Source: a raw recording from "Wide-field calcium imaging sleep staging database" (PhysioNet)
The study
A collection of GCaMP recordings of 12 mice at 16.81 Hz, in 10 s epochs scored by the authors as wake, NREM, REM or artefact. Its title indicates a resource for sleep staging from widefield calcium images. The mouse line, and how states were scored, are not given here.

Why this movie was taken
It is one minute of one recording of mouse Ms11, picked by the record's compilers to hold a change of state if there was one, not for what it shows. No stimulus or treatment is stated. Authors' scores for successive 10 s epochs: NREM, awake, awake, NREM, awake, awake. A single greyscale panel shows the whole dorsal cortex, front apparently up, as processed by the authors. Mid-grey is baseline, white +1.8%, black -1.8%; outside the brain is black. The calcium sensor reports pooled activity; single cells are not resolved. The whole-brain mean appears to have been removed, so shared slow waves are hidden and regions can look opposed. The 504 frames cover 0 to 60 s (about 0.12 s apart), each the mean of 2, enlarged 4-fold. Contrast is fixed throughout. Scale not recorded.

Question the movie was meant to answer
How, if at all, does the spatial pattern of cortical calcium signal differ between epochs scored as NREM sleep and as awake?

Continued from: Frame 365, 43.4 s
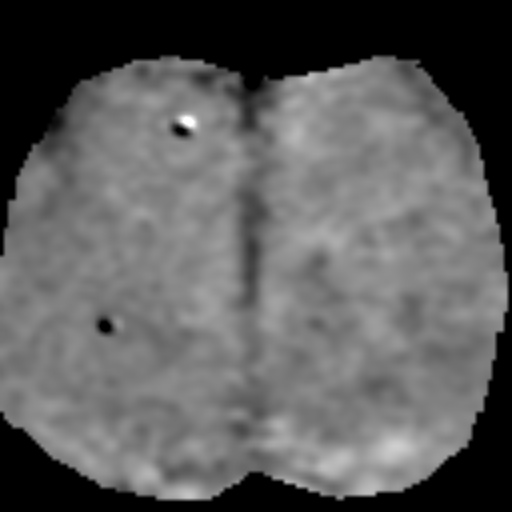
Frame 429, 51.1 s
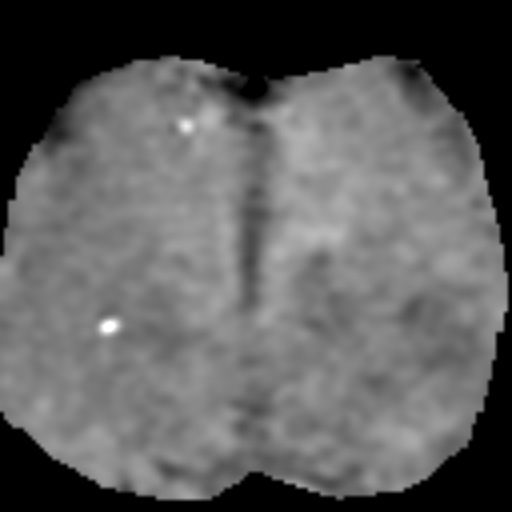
The awake-scored animal's burst gives way to a lasting deficit on one side, while the frontal-parietal division weakens and rebuilds without a change of score. Anterolateral cortex of the spotted hemisphere sinks to about 1.1% below baseline by 43.8 s, stays there until about 48.5 s and eases by 49.7 s; its counterpart darkens far less. A similar deficit followed the 20.3 s burst, so delayed blood volume after activity becomes more plausible, although a held face or head posture would also fit.

Medial parietal dips, stronger in the unspotted hemisphere, persist to 47.0 s, almost vanish near 47.7 s, and return on both sides at 48.5 s behind the arch of probable retrosplenial and medial motor activity. By 49.7 s the dip spreads into probable somatosensory cortex, closely resembling the NREM-scored pattern at 35.1 s; at 51.1 s it is weaker and split. Parietal areas may fall out of step with frontal ones during quiet wakefulness or drowsiness, so this border does not separate the scores.

Far posterior cortex, probably visual, subsides from its raised level and drops for one frame at 47.4 s, as at 33.4 s, but no anterolateral burst follows. The frontal spot loses its dark half at 48.8 s and the posterior spot flips bright at 50.3 s, separate local changes that make the frontal spot a poorer test for whole-brain movement than I assumed.

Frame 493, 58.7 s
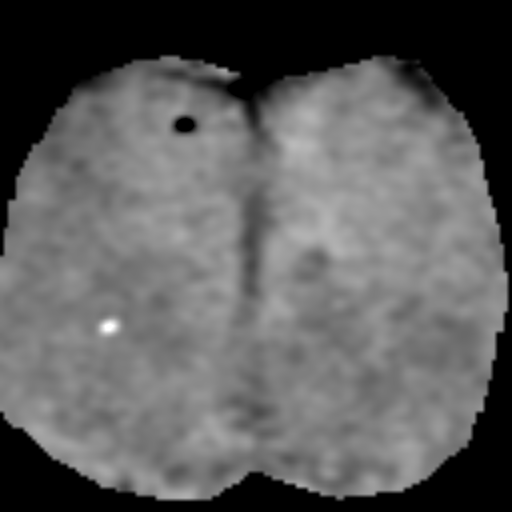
The awake-scored cortex keeps its frontal-parietal division through most of this interval, with only small movement-like events. Near 51.7 s both anterolateral margins rise briefly by about half a percent, to near baseline, while far posterior cortex of the unspotted hemisphere dims for about a second. At 58.5 s that posterior tissue drops by about half a percent for one frame and recovers, the same flicker as at 33.4 s in scored NREM. Small head or body movements are the likeliest cause of both.

The arch of probable retrosplenial and medial motor activity is sharpest in the unspotted hemisphere at 54.9 s. By 57.4 s the parietal dip broadens on both sides and reaches probable somatosensory cortex; by 58.7 s it weakens to a small medial focus and a diffuse lateral zone. Partly shared thalamic or cortical drive during quiet wakefulness could produce this. Its presence in the fourth wake-scored epoch confirms that the border alone does not separate the scores, although subtraction may hide a global difference.

In the spotted hemisphere, a small patch of probable medial visual or caudal retrosplenial cortex is raised at 54.9 and 56.2 s, then fades. Local neuronal activity is possible, but the lack of a matching patch opposite leaves a vascular source open.

The frontal spot turns progressively from bright to wholly dark by 56.2 s while the posterior one stays bright, so slow local drift is plausible here.

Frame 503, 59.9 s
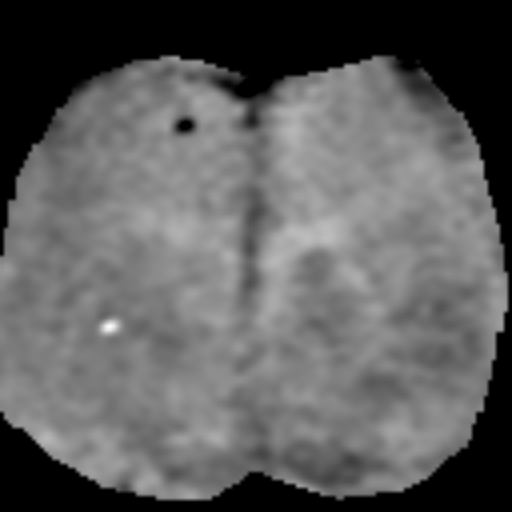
The awake-scored cortex ends the minute with its frontal-parietal division almost unchanged and no anterolateral burst. In the unspotted hemisphere, the medial parietal dip persists, the arch of probable retrosplenial and medial motor activity sharpens a little around it from about 59.3 s, and a lateral dip, probably in somatosensory cortex, deepens by 59.5 s and stays patchy to 59.9 s. The spotted side shows only a faint counterpart. Such small fluctuations on a standing division suit partly shared thalamic or cortical drive during quiet wakefulness.

Medial visual or caudal retrosplenial cortex on the unspotted side dims only slightly from 59.7 s, little more than its usual variation. The opposite raised patch returns between 59.0 and 59.8 s, so I was wrong that it had simply faded.

Across this minute, the border appears under both scores. The largest anterolateral swings fall in wake-scored epochs, but a smaller flare occurred at 4.2 s under a NREM score, and brief caudal drops occurred under both. These events probably mark movement as much as neuronal activity, and the subtracted mean could hide the slow waves that define NREM.

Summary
Sensory, motor and association areas of the mouse cortex share thalamic, brainstem and callosal input. GCaMP reports their pooled calcium, here relative to an apparently subtracted whole-brain mean. A weak division stands through almost the whole minute: frontal-motor cortex, with an arch of probable retrosplenial and medial motor tissue, stays about 0.3% above medial parietal and probable somatosensory cortex in the unspotted hemisphere, and about half that in the other. It waxes (4.9, 12.6, 15.3, 25.7, 35.0 and 38.9 s) and nearly vanishes (8.8, 22.9, 36.3, 42.8 and 47.5 s) within about half a second to a few seconds, so these areas probably fluctuate under partly shared drive. Its constant part could also be a fixed offset left by the processing.

Anterolateral, probably orofacial, cortex brightens at 4.2 s in scored NREM and at 11.5, 15.6-17.7 (one side onward to 20.6 s), 20.3 and 42.1-42.6 s in scored wake. Multi-second deficits follow the 20.3 and 42.1 s bursts on the spotted side. Jumps of about 2% in 0.12 s are too fast for GCaMP alone and suggest face or head movement shifting the tissue edge, perhaps with real orofacial firing. Caudal tissue drops for one or two frames at 3.8, 10.9, 33.4, 37.6, 38.9, 41.9, 47.4 and 58.5 s, with much the same pattern each time; anterolateral bursts follow the drops at 3.8, 10.9 and 41.9 s by a fraction of a second.

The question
The movie answers this only partly, and the regional map hardly differs between scores. Averaged cortical maps for NREM and wake, edges excluded, are nearly identical (r = 0.98). The frontal-parietal contrast is 0.30 and 0.31% in the two NREM epochs and 0.29-0.40% in the four wake epochs, and it crosses the boundaries at 10, 30 and 40 s without an abrupt switch. Regional fluctuations at 0.5-2 Hz are at most marginally larger in NREM. The largest anterolateral swings fall in wake-scored epochs (15.6-23.6 s, 41.9-43 s), but they are no reliable marker: a smaller flare occurs in NREM at 4.2 s, quiet wake lacks large swings (52-60 s), and another recording of this mouse shows paired anterolateral brightening in a NREM-scored epoch. Caudal drops occur four times under each score. Small movements or micro-arousals, which in other mice often last under 4 s (PMC13183868), could therefore be hidden in 10 s epochs. There are only two NREM epochs from one animal, and subtraction of the mean would hide slow waves common to the whole cortex, so similar maps do not show that the two states have similar activity.

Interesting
1. The frontal-parietal division is about twice as strong in the unspotted hemisphere. Its hemispheres may be unequally coupled, or the optics may differ. I am confident of the asymmetry here, unsure of its cause. Repeat it across mice with the mean retained, haemodynamic correction and bilateral electrodes.

2. Anterolateral activity is one-sided at 17.7-19.9 s, and the unspotted side leads at 15.6 and 20.3 s, although the spotted side dominates at 4.2 and 42.2 s. Lateralised face or jaw movement could drive opposite orofacial cortex. My confidence is low to moderate because edge motion contaminates it. Combine face video and jaw muscle recording with imaging in GCaMP and calcium-insensitive GFP mice.

3. The brief caudal drops, stronger on the unspotted side, appear equally often in scored sleep and wake, and three come just before anterolateral bursts. They are too fast for blood volume or calcium clearing, so they are probably twitches or postural shifts. I am confident of the drops and fairly confident that they are not neural silence. Neck muscle recording and reflectance imaging would test this, and could turn an artefact into a marker of micro-arousals.

